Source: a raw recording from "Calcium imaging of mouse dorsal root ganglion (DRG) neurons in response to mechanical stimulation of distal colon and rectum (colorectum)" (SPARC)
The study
The authors keep DRGs connected to the colorectum ex vivo, apply mechanical stimuli (distension, mucosal shear) and then chemicals to the gut, and record which sensory neurons respond and in which ganglia they lie.

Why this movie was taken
It is one of many routine recordings, not chosen for its content. It shows an L6 DRG from a female mouse, 19.7 weeks, zymosan group (not explained). VGLUT2 sensory neurons express GCaMP6f, brighter when calcium rises. The stimulus, read from the file name, is fluid flow along the colorectal lining; onset times are not recorded. Top: widefield fluorescence, reduced in size. Bottom: the same field, aligned, each spot's rise over baseline relative to its surroundings (black none, white 5%), lightly smoothed in space and time. It hides field-wide changes; focus shifts, movement or debris can light it up, and rings or crescents during shifts are probably dust. 175 frames, one in 12 of 2100 kept, 0 to about 35 s (timed from this mouse's other recordings), so brief events can be missed. Scale unknown. Few of a ganglion's neurons serve the colon.

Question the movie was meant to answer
Do any neurons in this ganglion change their calcium signal during mucosal shear, and if so which, where and when?

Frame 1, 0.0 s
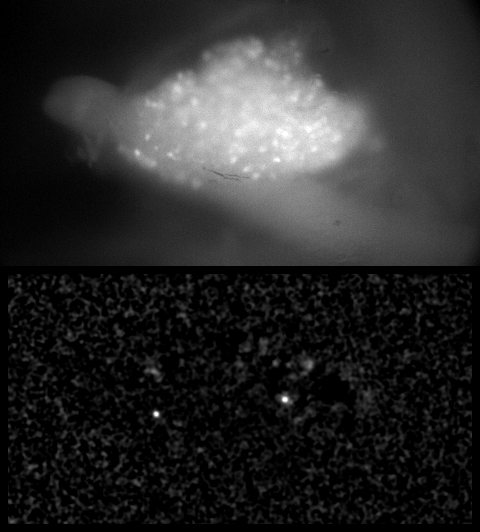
The L6 dorsal root ganglion holds the cell bodies of sensory neurons, each with one axon that splits toward a peripheral target and the spinal cord. In mice, L6 afferents reach the colorectum largely through the pelvic nerve. Flow along the mucosa can deform their endings and open mechanically gated channels. If spikes then invade the soma, voltage-gated channels admit calcium and GCaMP6f brightens. The experiment asks which of these VGLUT2 neurons respond to shear. Only a few should, because most L6 neurons serve other tissues.

The ganglion is mostly quiet now. Its packed somata glow at rest, which reflects reporter level, depth and resting calcium as much as activity, and the dimmer tissue continuing from its edges is probably root or nerve. Two compact spots already stand above their baselines: one in the densely packed middle of the ganglion, the other near its margin beside the rounded stump. Both fall on or near small bright somata, so two neurons probably have raised calcium. Fainter, broader patches could be weak activity or out-of-focus light.

Because shear onset is unrecorded, the two could be spontaneously active, still recovering from earlier firing, or already driven by flow. Their time course will help separate a decaying transient from repeated firing.

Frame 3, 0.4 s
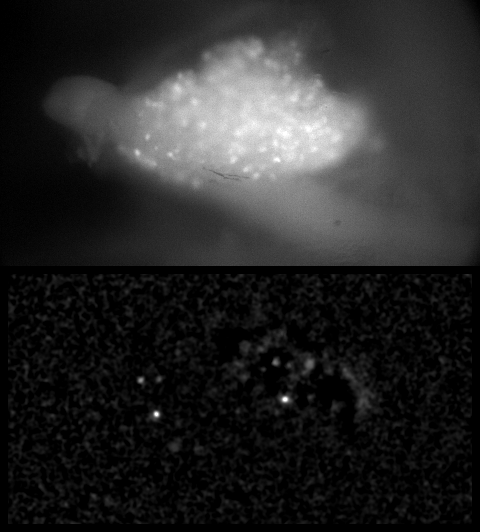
The same two neurons keep their calcium raised, and two more near the stump may be joining them. Neither original spot fades over 0.4 s. That interval is too short to separate continued firing from a slow decline, because somatic calcium and GCaMP6f commonly take longer to recover. The display also tops out at 5%, so it could hide a change in their peaks.

Between these neurons and the upper margin, two small, weaker signals appear by 0.2 s and remain at 0.4 s. Their compact size and fixed positions fit two somata with modest calcium entry, perhaps from a few spikes, but a slight focus shift could also produce them. The diffuse patch just above them has gone, so it was probably not a sustained neuronal response.

The broad crescent at the ganglion's opposite end follows tissue rather than single somata, and more likely reflects slight movement or refocusing than a coordinated response. Nothing yet ties any of these signals to shear.

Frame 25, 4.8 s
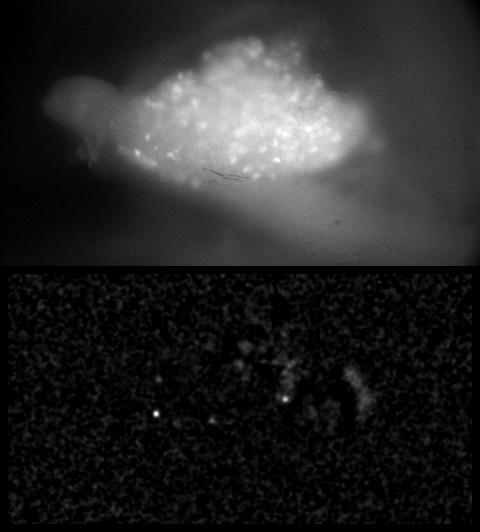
The active neurons are separating in time, which argues against one shared drive acting on them all. The neuron on the margin near the stump still reads close to the display's 5% ceiling, while the one in the dense middle holds its calcium until about 4 s and is clearly dimmer by 4.8 s. The central cell has probably slowed its firing, so pumps and exchangers are clearing its calcium, although it sits at the edge of a bright soma where slight drift would also change its light. The marginal cell may still be firing, or may carry a larger load whose decline the ceiling hides.

The weaker pair nearer the stump act in turn: one peaks at about 1.5 s and fades by about 3 s, while the other keeps building until 3 s and has lost more than half its signal by 4.8 s. In the upper-middle group another compact signal rises from about 2.8 s, peaks near 3% at 3.6 s and is almost gone by 4.8 s. Each fits a short burst with modest calcium entry. A faint compact spot now lies between the two main neurons, too weak to call a response.

The upper-middle patches keep changing shape and the far-end crescent persists, as slight tissue movement would produce. No synchronized onset marks the start of shear.

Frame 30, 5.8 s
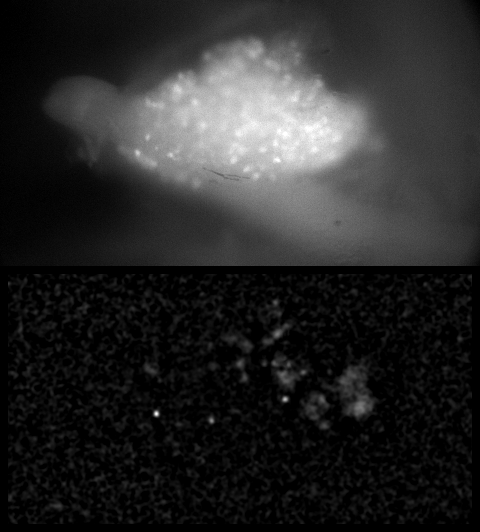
A large group of sensory neurons toward the ganglion's far end begins to take up calcium together, the first sudden shared change in the recording. From about 5.6 s GCaMP6f brightens across that region, and by 5.8 s it averages about 3% above its level a second earlier, while the stump end stays flat. The streak near the upper margin and patches in the upper part begin to strengthen at the same moment. The far-end light is diffuse, probably because many of the recruited somata lie at different depths, above or below focus.

The tissue jolts slightly at about 5.4 s, by less than a tenth of a soma's width. Movement alone is a poor explanation for the brightening: shifting or refocusing packed cells moves light from place to place, whereas here a whole region gains light. Flow starting in the colorectum could both tug on the attached nerve and excite mechanically sensitive endings, but its timing is not recorded.

The marginal neuron near the stump stays high and does not join the change. The central one remains above baseline, and the faint spot between them has held its position for over a second, making a third, weakly active neuron more plausible.

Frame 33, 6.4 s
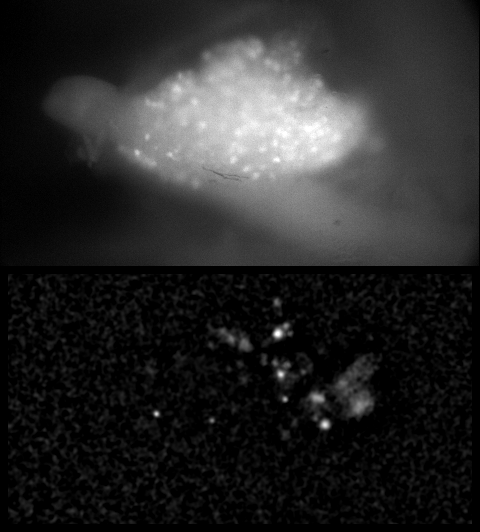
The shared recruitment spreads and peaks, with more than a dozen compact or diffuse signals rising together. Nearly all start between 5.6 and 6.0 s: a neuron near the lower margin toward the far end, others just above it, one near the upper margin, and several in the upper-middle group. Averaged over the far-end region, GCaMP6f reaches about 4% above its earlier level by 6.4 s and the upper part about 2%, while the stump end gains less than 0.5%, no more than the tissue beyond the ganglion. The map subtracts each spot's surroundings, so it understates this rise.

Ramps over half a second to a second fit GCaMP6f summing calcium from successive spikes. A common onset in many neurons of one region, with the stump end quiet, is what a stimulus to the organ they supply would produce. Shear is therefore the leading explanation, although pressure from the arriving fluid or a tug on the nerve could also excite these afferents.

Meanwhile the marginal neuron near the stump begins to fall from the ceiling, and the central neuron and the weak third cell hold roughly steady. Their activity began earlier and looks independent of the new drive.

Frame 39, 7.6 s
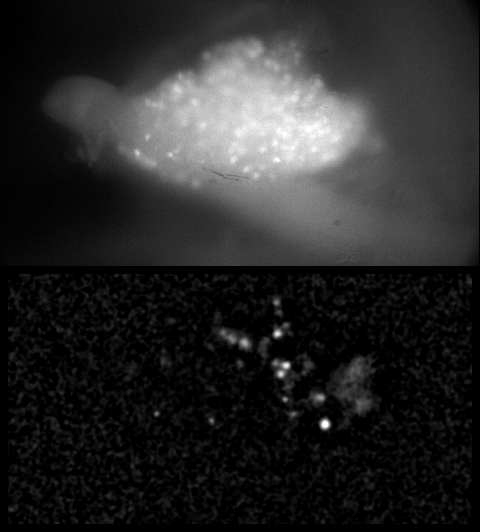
The recruited neurons now hold raised calcium but begin to differ from one another. The neuron near the lower margin toward the far end climbs fastest, reaching the display's ceiling by about 6.8 s and staying there, as sustained firing would produce. The upper-margin neuron peaks by 6.6 s and dims somewhat but stays raised. In the upper-middle group, a second compact signal climbs from about 6.6 s beside the first, a neuron recruited later.

The signals just above the strong lower-margin neuron weaken slightly along with the broad far-end patches, but the whole region still averages about 3.5% above its earlier level. They are best read as members of the same responding cluster. Nearer the upper margin, a diffuse band sharpens into bead-like spots, which rose with the rest from about 6 s and probably mark several active somata close together.

The marginal neuron near the stump loses more than half its signal, so it is probably clearing calcium after its firing slowed. Its fall while the far end stays active again sets it apart from the shared response. The tight common onset favours a stimulus such as shear, and the spread afterwards suggests that each afferent adapts at its own rate.

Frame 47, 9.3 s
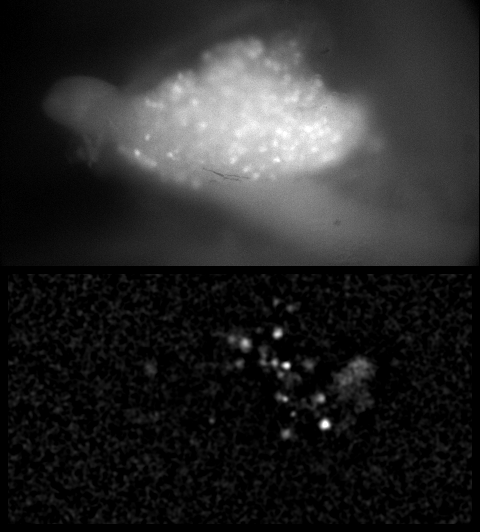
The shared response is now waning slowly, cell by cell. The far-end region still averages almost 3% above its level before the onset at about 5.6 s, and the strong lower-margin neuron stays at the display's ceiling, more than two seconds after reaching it. When the colorectum was probably distended in other recordings of this same ganglion, the same far-end and upper regions brightened and then lost half their signal in under a second at the end of a step. Calcium here can evidently be cleared fast, so the prolonged signals probably need continued, gradually adapting firing.

The upper-margin neuron and one upper-middle cell also stay raised, while that cell's close neighbour fades by about 8.4 s, fitting a shorter burst. One more neuron strengthens near the lower margin, between the strong cell and the ganglion's middle, from about 8.2 s to 8.9 s. Of the bead-like spots, the one nearest the ganglion's middle persists as another fades, making it the likeliest soma.

The first marginal neuron nears baseline. The central one does not: it dips at about 8 s and recovers to more than half the ceiling, so it may be firing occasionally, although drift of the bright soma beside it could add to the signal.

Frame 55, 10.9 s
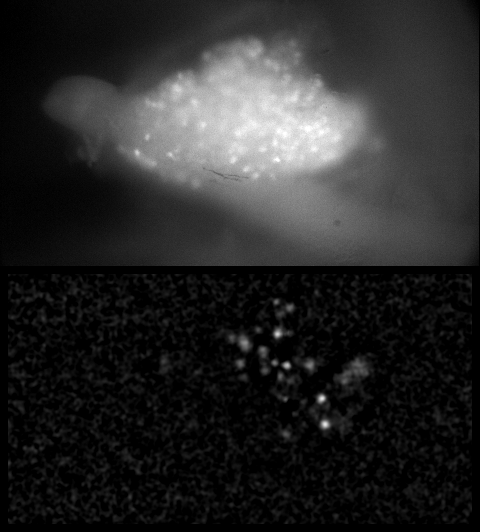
The shared response keeps declining, but one member of the far-end cluster gains calcium. The cell beside the strong lower-margin neuron tightens and strengthens from about 9.3 s to 10.5 s while the far-end patches keep shrinking, then eases slightly. It has probably increased its firing, so calcium entry again outpaces clearance. The strong neuron goes the other way: after about three and a half seconds at the ceiling it dims by 10.7 to 10.9 s, as slowing or adapting firing would produce. These opposite changes in close neighbours argue against one focus shift.

The neuron that strengthened near the lower margin at about 8.2 s is now fading, and a small pair of spots between it and the upper group nearly disappears, fitting brief calcium loads being cleared. The upper-margin and upper-middle cells remain raised but weaken. Two softer signals among the upper group strengthen modestly, perhaps neurons recruited late or deeper somata.

By 10.9 s the far-end region has lost more than half of the light it gained near 6 s. The loss is gradual, with no sharp common offset to mark the end of a stimulus.

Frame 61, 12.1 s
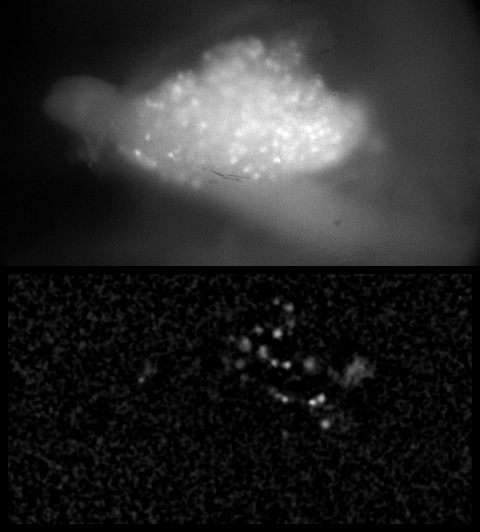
A neuron beside the cell that strengthened at about 10 s takes up calcium for a second time, while the lower-margin pair clears. It brightened with its neighbours in the shared rise near 6 s and had sunk back by about 10.5 s; it climbs again from about 11.1 s and nearly matches its neighbour by 12.1 s, a ramp that fits calcium summing over successive spikes. The two cells of the pair dim from 10.9 s but stay above baseline, as expected if firing slows and pumps and exchangers outpace entry.

The ganglion jolts again at about 11.5 s, more than it did before the shared rise. This time the far-end region as a whole barely changes in brightness; light increases along some edges and falls along others. That contrast supports real calcium entry near 6 s. Over the same moment a short string of beads brightens toward the ganglion's middle, including the central spot beside its bright soma, so displaced edges explain the beads better than new firing.

Among the upper-middle group, one softer signal becomes more compact and holds, making a slowly recruited neuron more plausible. A faint spot emerges near the stump from about 11.7 s, too weak to call. The far-end patch persists but is weaker than before.

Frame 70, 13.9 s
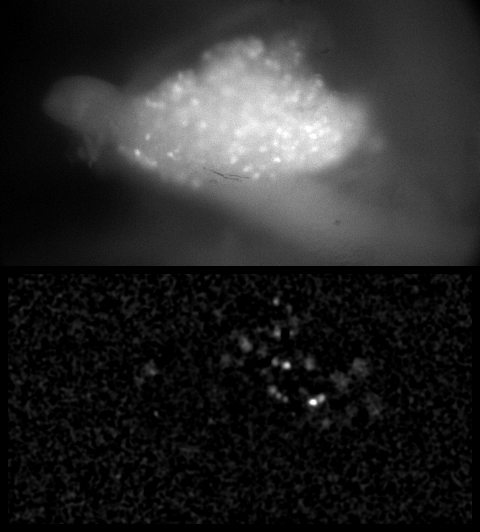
The neuron in its second bout beside the lower-margin pair looks like a real responder. It holds its position and gains calcium while the cells around it lose theirs. It rises steeply until about 12.3 s, pauses, and climbs again after about 13.3 s to reach the display's ceiling by 13.7 to 13.9 s, as renewed or accelerating firing would produce. The adjoining cell dims slightly, and the once-strong lower-margin neuron sinks almost to baseline, completing its calcium clearance about seven seconds after it peaked. Such opposite changes in touching somata are hard to explain by one focus shift.

In the upper-middle group, one cell brightens modestly by 13.3 s and stays raised as several others fade, and one of the upper-margin cells nearly disappears. These probably reflect firing that is slowing, though a dark gap opening beside one of the fading cells suggests some tissue movement too. The bead string persists, but its strength shifts toward the ganglion's middle, so separate cells remain possible but unproven. The spot near the stump sharpens, then blurs, and is still too weak to call.

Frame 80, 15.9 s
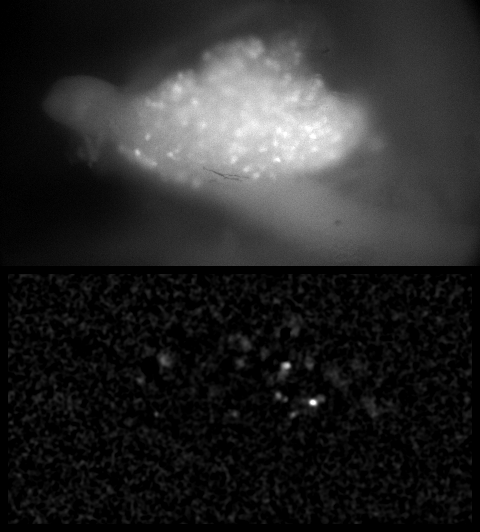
One neuron now dominates the ganglion: the far-end cell in its second bout beside the lower-margin pair stays at the display's ceiling from 13.9 to 15.9 s, while its adjoining cell fades to a faint remnant. Continued firing probably sustains its calcium, though the ceiling could hide a slow decline. Its fixed position through other changes nearby strengthens the case for a real response.

The brightest upper-middle neuron also stays raised as its close neighbour clears calcium. Another upper-group signal appears by about 14.3 s and largely fades by 15.3 s, as a short burst would produce, though movement could contribute. The upper-margin cell persists until 15.5 s, then is lost by 15.9 s. The bead string weakens unevenly, which favours separate cells over one displaced edge.

Near the stump, a small spot sharpens around 14.9 s and then fades, perhaps a brief neuronal response. The broader patch there at 15.9 s lies beside a dark area, so movement is likelier. The shared rise that began near 6 s has now almost gone from the far-end region, fading gradually rather than ending at one moment.

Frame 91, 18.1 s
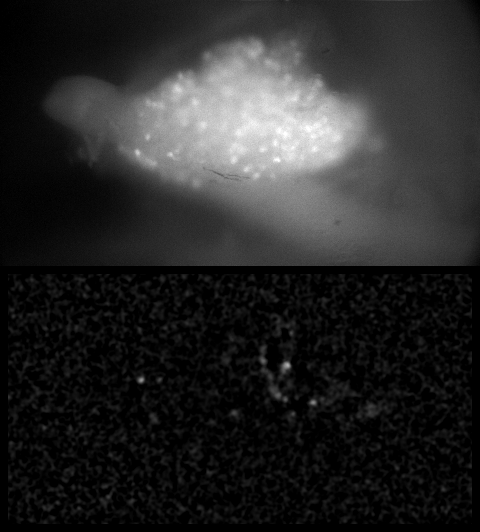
The neuron that dominated the ganglion is now clearing its calcium, while another near the stump probably begins to fire. The dominant cell stays near the display's ceiling until about 16.9 s, then dims steadily to a modest signal by 18.1 s. Its firing has probably slowed or stopped, letting pumps and exchangers outpace calcium entry. The brightest upper-middle neuron stays raised throughout, so the decline is not shared.

The stump-side signal is barely visible at 15.9 s and strengthens in place, most clearly from 17.3 to 17.7 s, then holds. This fits a small calcium load built by a few spikes. A fainter spot beside it at 18.1 s is too weak to call.

From 17.7 s a crescent forms around a dark gap beside the upper-middle neuron and takes in part of the bead string. Movement or dust explains this better than coordinated firing, and it weakens my case for the beads as separate cells. Shear timing remains undetermined.

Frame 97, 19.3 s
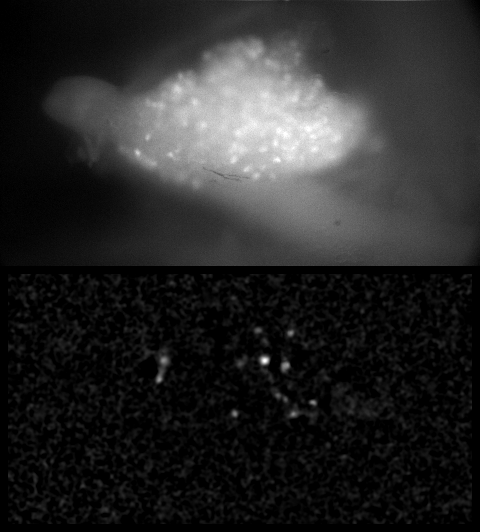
A neuron in the upper-middle group probably begins firing strongly beside the one already active. Its signal starts as one bead in the crescent and brightens in place from 18.1 s, nearing the display's ceiling by 19.3 s while the rest of the crescent fades. This ramp fits calcium summing over successive spikes, so I was too quick to assign the whole crescent to movement or dust. Its neighbour dims slightly. The once-dominant lower-margin cell rebounds briefly near 18.5 s, as a few more spikes would cause, and then loses more calcium.

Four weaker signals become compact from about 18.7 s: two toward the upper margin and two lower in the ganglion. They may be neurons recruited together, but movement could reveal bright somata in the same way. The ganglion as a whole does not brighten as it did near 6 s, so a second shared drive is doubtful.

Near the stump, the spot I called a probable response is lost by about 19 s. A patch beside it reshapes into a streak next to a dark area, so tissue movement or drifting debris now explains that region better than firing.

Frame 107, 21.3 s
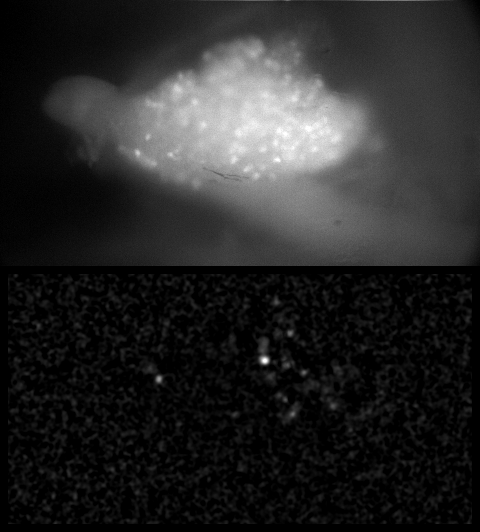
The upper-middle neuron that ramped up by 19.3 s stays at or near the display's ceiling for two more seconds, so it is probably still firing, although a large load clearing slowly would look similar. Its compact signal keeps its place while the fainter spots around it rearrange, which strengthens the case for a real response. The previously active neighbour dims further, probably as its calcium is cleared.

Of the four weak signals that appeared around 18.7 s, two fade between about 20 and 21 s, one low in the ganglion blurs into a broader smear, and one near the upper margin persists. They could be brief bursts, but a dark gap, a reshaped arc of beads and a broader far-end patch accompany the change, so tissue movement explains it at least as well. The case for a second shared drive is therefore weak.

Near the stump, the streak shrinks to one compact spot that persists through 21.3 s. That makes an active neuron there more plausible than I allowed, though a displaced bright soma remains possible.

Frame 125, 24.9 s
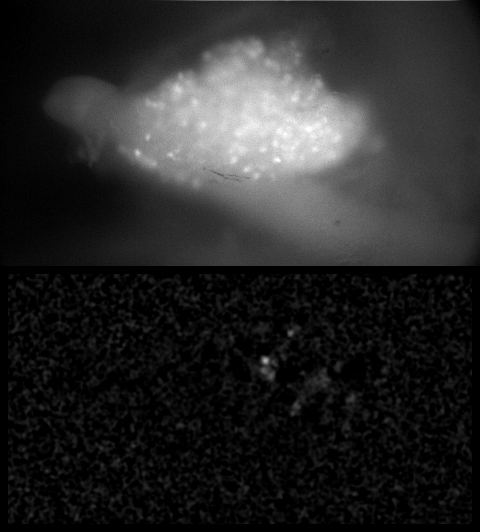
The upper-middle neuron is now clearing its calcium, after staying at or near the display's ceiling for about four seconds. It is still bright at 23.1 s, then dims in place from 23.7 s to a moderate signal by 24.9 s. Its firing has probably slowed or stopped, so pumps and exchangers outpace calcium entry. The earlier dominant cell near the lower margin showed a similar plateau and decline, suggesting that separate neurons can fire in prolonged bouts at different times. The weak upper-margin signal persists, so the decline is not fully shared. The central spot that was bright at the start, and has stayed weakly raised since, finally reaches baseline by about 23 s.

A softer signal just below the fading neuron grows from about 23.7 s. It could be another soma taking up calcium, but dark gaps open nearby and the diffuse far-end patch changes shape, so movement is a strong alternative.

Near the stump, the compact spot joins a crescent around a dark hole at 22.5 s and is gone by 23.7 s. Drifting dust or movement now explains it better than the active neuron I favoured at 21.3 s. Nothing in this interval resembles the common onset seen near 6 s.

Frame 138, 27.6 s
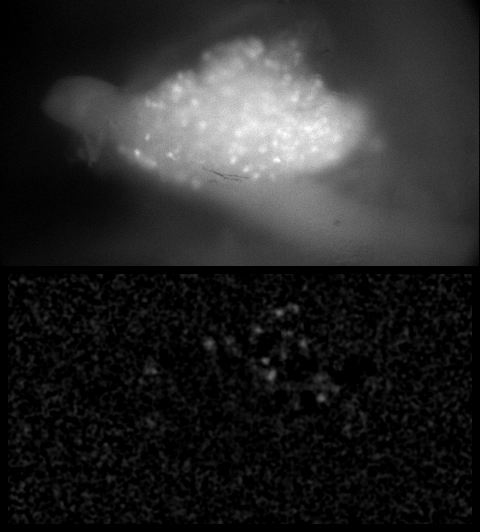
The upper-middle neuron's calcium clearance stalls before resuming, so my earlier suggestion that it had slowed or stopped firing was too simple. Its signal stays moderate to bright through 26.8 s, then drops clearly by 27.6 s, which fits a few further spikes topping up calcium before pumps and exchangers catch up. Just below it, the softer signal holds its place and now outshines the cell above. These differing time courses make a second active soma more plausible than I allowed, despite the dark gap beside it.

A compact spot on a small bright soma near the lower margin appears at 25.3 s and is gone by 26.8 s, perhaps a weak, brief neuronal response. Toward the far end, a signal returns from about 27 s and tightens by 27.6 s. It lies where the cell beside the strong lower-margin neuron brightened at about 10 s, so this may be the same neuron firing again rather than a late recruit.

Several faint spots also gather around the upper group and toward the stump, but those in the upper arc flicker and reshape around dark gaps, so movement explains them better than a shared response to shear.

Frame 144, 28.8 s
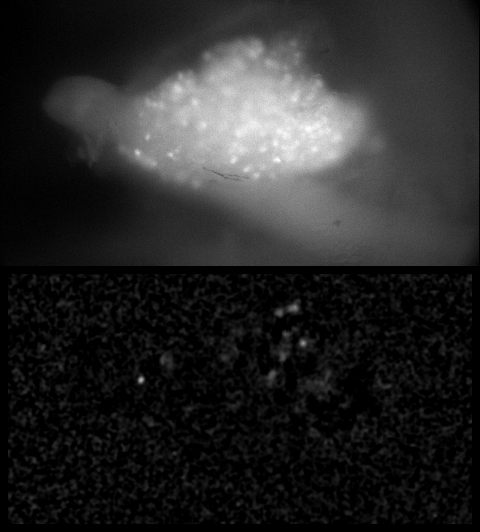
The long-active upper-middle neuron finishes clearing its calcium, while a spot at the ganglion's edge near the stump flares in a way that is hard to credit to a neuron. The edge signal climbs steeply from about 28.2 s to a peak at 28.6 s, as a quick burst of spikes would make it. However, it lies where spots came and went before, the tissue jolts at 27.4 to 27.8 s, and a softer patch and a dark gap open beside it. Movement or drifting dust is at least as likely.

The upper-middle cell is lost by about 28.2 s; the softer signal below it outlasts it but weakens, which keeps them plausible as separate somata. Near the upper margin, two adjoining signals brighten by 28.0 s, then one falls by nearly half while the other holds, favouring two neurons with different firing. Another upper-group spot gains gradually from about 27.2 s through 28.8 s and is a good candidate for slowly building calcium.

The far-end signal that returned at about 27 s peaks at 27.8 s and fades by 28.6 s, so it was at most a brief response. These mixed rises and falls mark no shared drive.

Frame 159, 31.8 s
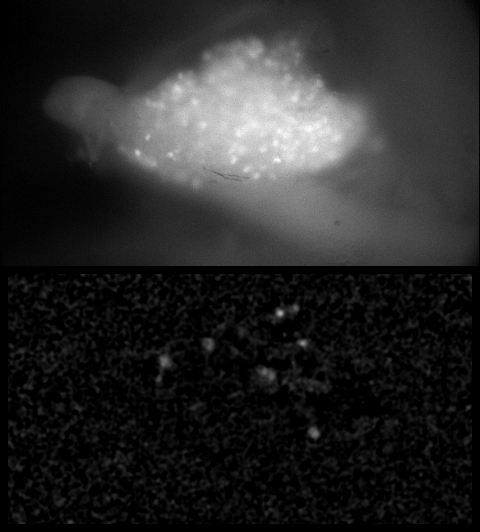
One upper-margin neuron probably fires in repeated short bursts while its close neighbour stays steadily active. Its signal falls and rises in a regular cycle, peaking near 29.8 s and again near 31.6 s, and the neighbour holds at about 2% until 31 s before easing. A slow oscillation like this is within reach of the sensor, since GCaMP6f in mouse DRG somata can follow single spikes at up to 4 Hz [PMC6513768]. The tissue's small shifts do not follow the cycle, but with few frames kept, a faster rhythm could be misread as a slow one.

Near the lower margin toward the far end, a soft signal that was faint at 28.8 s builds slowly until about 31.4 s and holds. Such a gradual ramp fits a soma firing at low rate, probably out of focus, though slow drift could imitate it. One upper-group neuron keeps its calcium raised throughout, so its drive is independent of these changes.

The edge signal near the stump fades between 28.8 and 30.2 s, and a weaker spot later appears beside its old position rather than on it, which fits drifting dust or movement better than firing. The softer signal below the upper group broadens into two lobes, perhaps adjoining somata. By 31.8 s, two compact patches strengthen toward the stump; whether they persist will test recruitment against refocusing.

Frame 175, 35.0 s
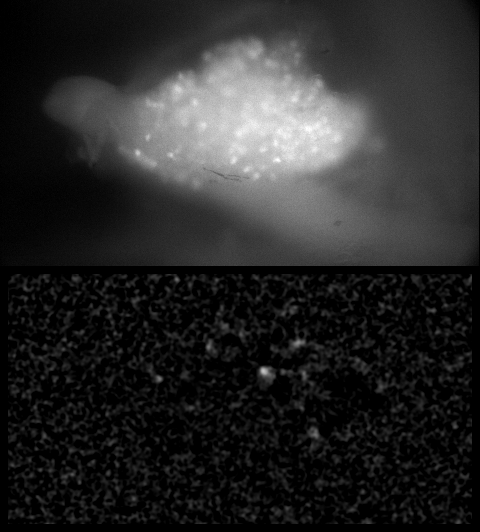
The recording ends with one neuron below the upper group still holding raised calcium. Its two-lobed signal tightens by 32.8 s, and one lobe stays compact and brightest through 35.0 s. Continued firing in one soma is probable, with the weaker lobe a neighbour or out-of-focus light. The lower-margin neuron also stays raised, near 2%, with only small dips, so its calcium entry roughly balances clearance. The cycling upper-margin signal makes one more rise to a peak at about 33.2 s and is lost by 35.0 s, and the steadily active upper-group neuron dims after 33.4 s as its firing slows.

The patches toward the stump only partly pass the persistence test. The one nearer the stump spreads, then vanishes by 34.0 s, leaving a smaller spot beside it that holds and then weakens, so movement explains the patch better. The other, at the edge of the upper group, brightens until about 34.2 s and could be a weakly active soma.

Overall, the one clear shared event was the rise that began at about 5.6 s in the far-end and upper parts of the ganglion and faded over about ten seconds. It is the best candidate for a shear response. The scattered bouts before and after it could be spontaneous, or late activity in the same afferents.

